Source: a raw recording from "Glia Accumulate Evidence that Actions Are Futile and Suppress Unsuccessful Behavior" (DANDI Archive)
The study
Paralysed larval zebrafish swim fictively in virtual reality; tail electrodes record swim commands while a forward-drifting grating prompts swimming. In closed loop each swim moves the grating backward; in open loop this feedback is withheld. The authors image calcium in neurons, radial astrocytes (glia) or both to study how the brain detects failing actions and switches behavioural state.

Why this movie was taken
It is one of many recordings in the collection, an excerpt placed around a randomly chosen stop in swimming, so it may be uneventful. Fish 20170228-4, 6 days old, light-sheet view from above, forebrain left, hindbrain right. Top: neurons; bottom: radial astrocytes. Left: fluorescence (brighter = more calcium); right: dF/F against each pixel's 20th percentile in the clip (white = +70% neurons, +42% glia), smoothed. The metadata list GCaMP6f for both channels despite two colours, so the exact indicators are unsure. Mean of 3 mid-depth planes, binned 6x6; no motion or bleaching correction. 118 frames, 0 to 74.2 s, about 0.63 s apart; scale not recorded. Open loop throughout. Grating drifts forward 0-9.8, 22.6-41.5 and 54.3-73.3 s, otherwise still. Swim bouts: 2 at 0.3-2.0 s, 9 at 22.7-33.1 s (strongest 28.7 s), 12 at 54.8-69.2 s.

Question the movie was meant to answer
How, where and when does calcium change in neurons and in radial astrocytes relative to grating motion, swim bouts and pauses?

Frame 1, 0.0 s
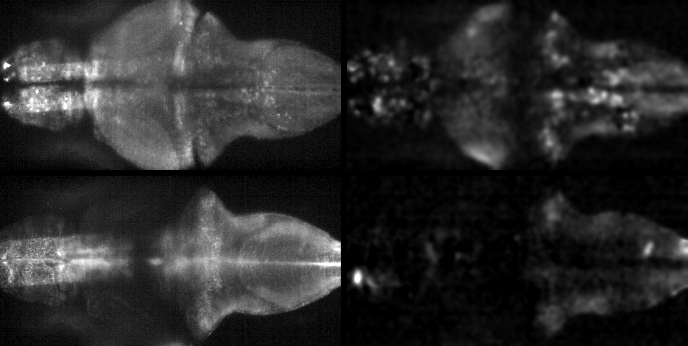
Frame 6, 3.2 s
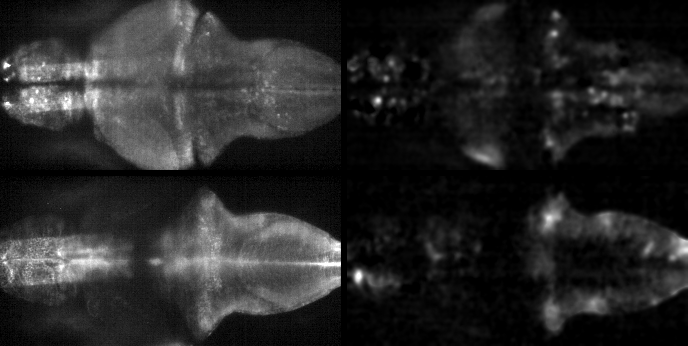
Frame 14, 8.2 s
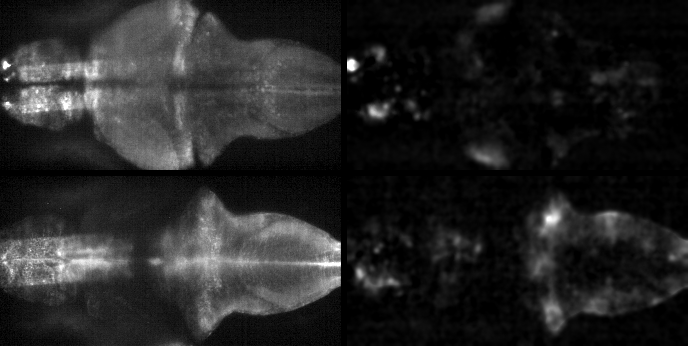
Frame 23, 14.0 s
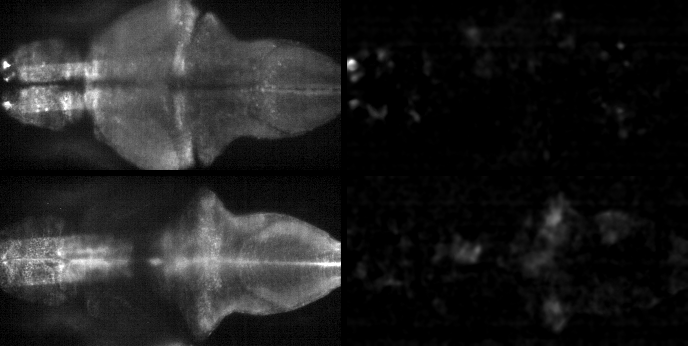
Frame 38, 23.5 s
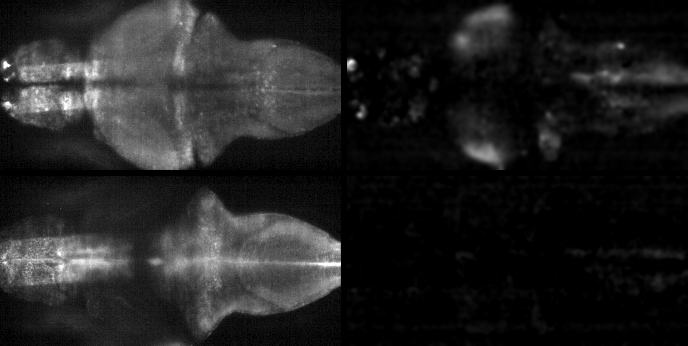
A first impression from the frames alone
Swimming stops at different glial calcium levels, so corner calcium is not a fixed stop threshold. Seen: in round 2 swimming ended with the corners near 9-11% and they rose afterwards. In round 3 the swim tracts stayed active at 66.0-67.9 s with corners at 12-20%, and the last bout came at 69.2 s. Swimming lasted about 10.5 s into drift in round 2 and about 15 s in round 3. Inference: the stop may depend on another glial region, the rate of rise, extracellular ATP/adenosine, or a downstream set point that adapted between rounds. Alternatively, the corners report effort without controlling the stop.

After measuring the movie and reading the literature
Fish pauses, then swims despite rising glial calcium
In one zebrafish larva, the last futile swims of two complete rounds came at different glial calcium levels (clearly so on the right side, only slightly on the left), and in one round the swim circuits fell silent for almost four seconds and then restarted while glial calcium was still rising.

Tests this question needs could not be run: many trials per fish, exact bout times, and perturbation of each glial region. What follows rests on one fish, two complete rounds and the end of a third.

Larval zebrafish whose swims achieve nothing stop trying, and radial astrocytes are thought to count the failures. The simplest version says swimming stops at a set glial calcium level. The first reader saw different levels in the front lateral corners of the hindbrain.

That observation holds, mainly on the right. At the last bouts of rounds 2 and 3 the right corner was at 7.8 and 21.6%, the left at 15.4 and 19.1%. Rises are steep, and one frame of timing error covers the left difference but not the right. Local baselines do not change this, and 155 of 167 off-midline blocks were higher at the end of round 3.

Round 3 was not one continuous run. Neuronal activity shows a 3.8 s gap beginning at 62.2 s in 23 of 24 analysis settings, against at most 1.9 s elsewhere within runs. The gap is inferred from neurons; bout times were not supplied. Corners were only 4-5% when it began. When activity returned, 119 to 134 of 167 glial blocks were above their level at the round 2 stop. The left corner was not, and 33 to 48 blocks were not. A steadily rising set point does not fit a pause beginning so low. The final stop is insecure because drift ended 4.1 s later.

Evidence against my reading should be weighed. With the gap counted as the stop, lateral-medulla glia were at 9.1, 9.3 and 9.0% in the three rounds, and in two other fish their stop levels differed less than those of the corners (21.6 and 17.2; 12.9 and 10.0%). A threshold outside the corners therefore remains possible, though only 33 of 167 blocks show such agreement and activity resumed above it. In the other fish, corner levels differed between stops in 2 of 4 movies, one with a wandering baseline; two were too noisy. The only other movie checked showed no pause-and-resume.

Drift is excluded and glial texture was nearly stable. Averaging three planes could mix cells but not create a gap in time; the excerpt cuts off round 1 and the end of round 3.

I infer, without testing it, that glial calcium lags effort and acts through further delayed steps; the nearest paper opened reports ATP lagging glial calcium (PMC12265949). What is left as new is a small, single-fish dissociation between corner level and stopping. The source paper could not be opened and may already show it.

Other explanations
1. A threshold in lateral-medulla (not corner) glia triggers the first pause and can be overridden. For: pooled levels 9.1, 9.3, 9.0% at 2.0, 33.1, 62.5 s; closer stop levels than the corners in 2 of 2 usable other fish. Against: region and event chosen after seeing data; sides split 8.7/8.2/9.5 left and 10.1/11.4/8.5 right; only 33 of 167 off-midline blocks have CV below .15; resumption at 13.2-14.7% and the last bout at 16.2%. About 25%.
2. Corner glia report effort without controlling the stop. Cannot be excluded; overlaps with the best explanation, about 40%.
3. Left corner alone is a threshold for the last bout (16.9, 15.4, 19.1%). Against: the pause began at 4-5%. About 10%.
4. Set point drifting upward. Against: round 3's pause began below round 2's stop level in both corners and in 120 of 167 blocks at 62.5 s. About 8%.
5. Fixed slope or integral. Left slopes 3.3, 3.6, 1.0 %/s; right 1.5, 1.8, 0.6; integrals 25 vs 85 and 11 vs 104 %.s. About 5%. Slopes at the pause (2.8, 3.1) do not exclude a slope rule for the first stop.
6. Artefact. In-plane drift excluded; glial texture correlation with the mean frame is stable (0.953 quiet, 0.944 round 3, 0.936 at the end), though a small late decline leaves slight axial change or calcium pattern change open. Averaging three planes could mix cells and contribute to side differences; it cannot create the neuronal gap in time. The excerpt was chosen around a stop in swimming and begins mid-round, so round 1 is incomplete and the clip ends as round 3 does. Near-midline glial signal tracks neurons and may be bleed-through, so it was left out of the 167 blocks. About 5%.
7. The last stop is an ordinary pause cut off by the end of drift. Not excluded.

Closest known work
Nearest: PMC12265949 (opened, passages): same behaviour and circuit; astroglial calcium, then lagging extracellular ATP, then adenosine suppress swimming. Left as new here: glial calcium level compared between stops, and one restart on a rising glial signal; both single-fish.
PMC13104814 (opened, passages): struggle-then-pause kernel, suppression after about 3 s; rejects a fixed oxygen threshold, not a glial calcium threshold.
PMC12889612 (opened, passages): astrocyte calcium tracks the disengaged state and is at baseline on recovery; here a brief restart occurs during the rise.
PMC12284069 (opened, passages): habenular astrocytes and coping; no threshold test in the passages read.
PMC8215280 (opened, passages): review summarising Mu et al.; no threshold value.
Duque 2024 (PMC11889991): could not be opened.

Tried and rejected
Drift, baseline shift and texture change as the cause. Slope or integral of corner calcium as a predictor of last bouts. Upward set-point drift. Search for hindbrain blocks with equal last-bout levels: 5% of 255 have CV below .15. My first draft said the fish resumed with glia above the round 2 stop level without qualification; this fails for the left corner and for 33-48 of 167 blocks and was narrowed. Whole-hindbrain averages were dropped as main evidence because they include possible midline bleed-through. rec_15986361 and rec_15986377 as replicates (too noisy).

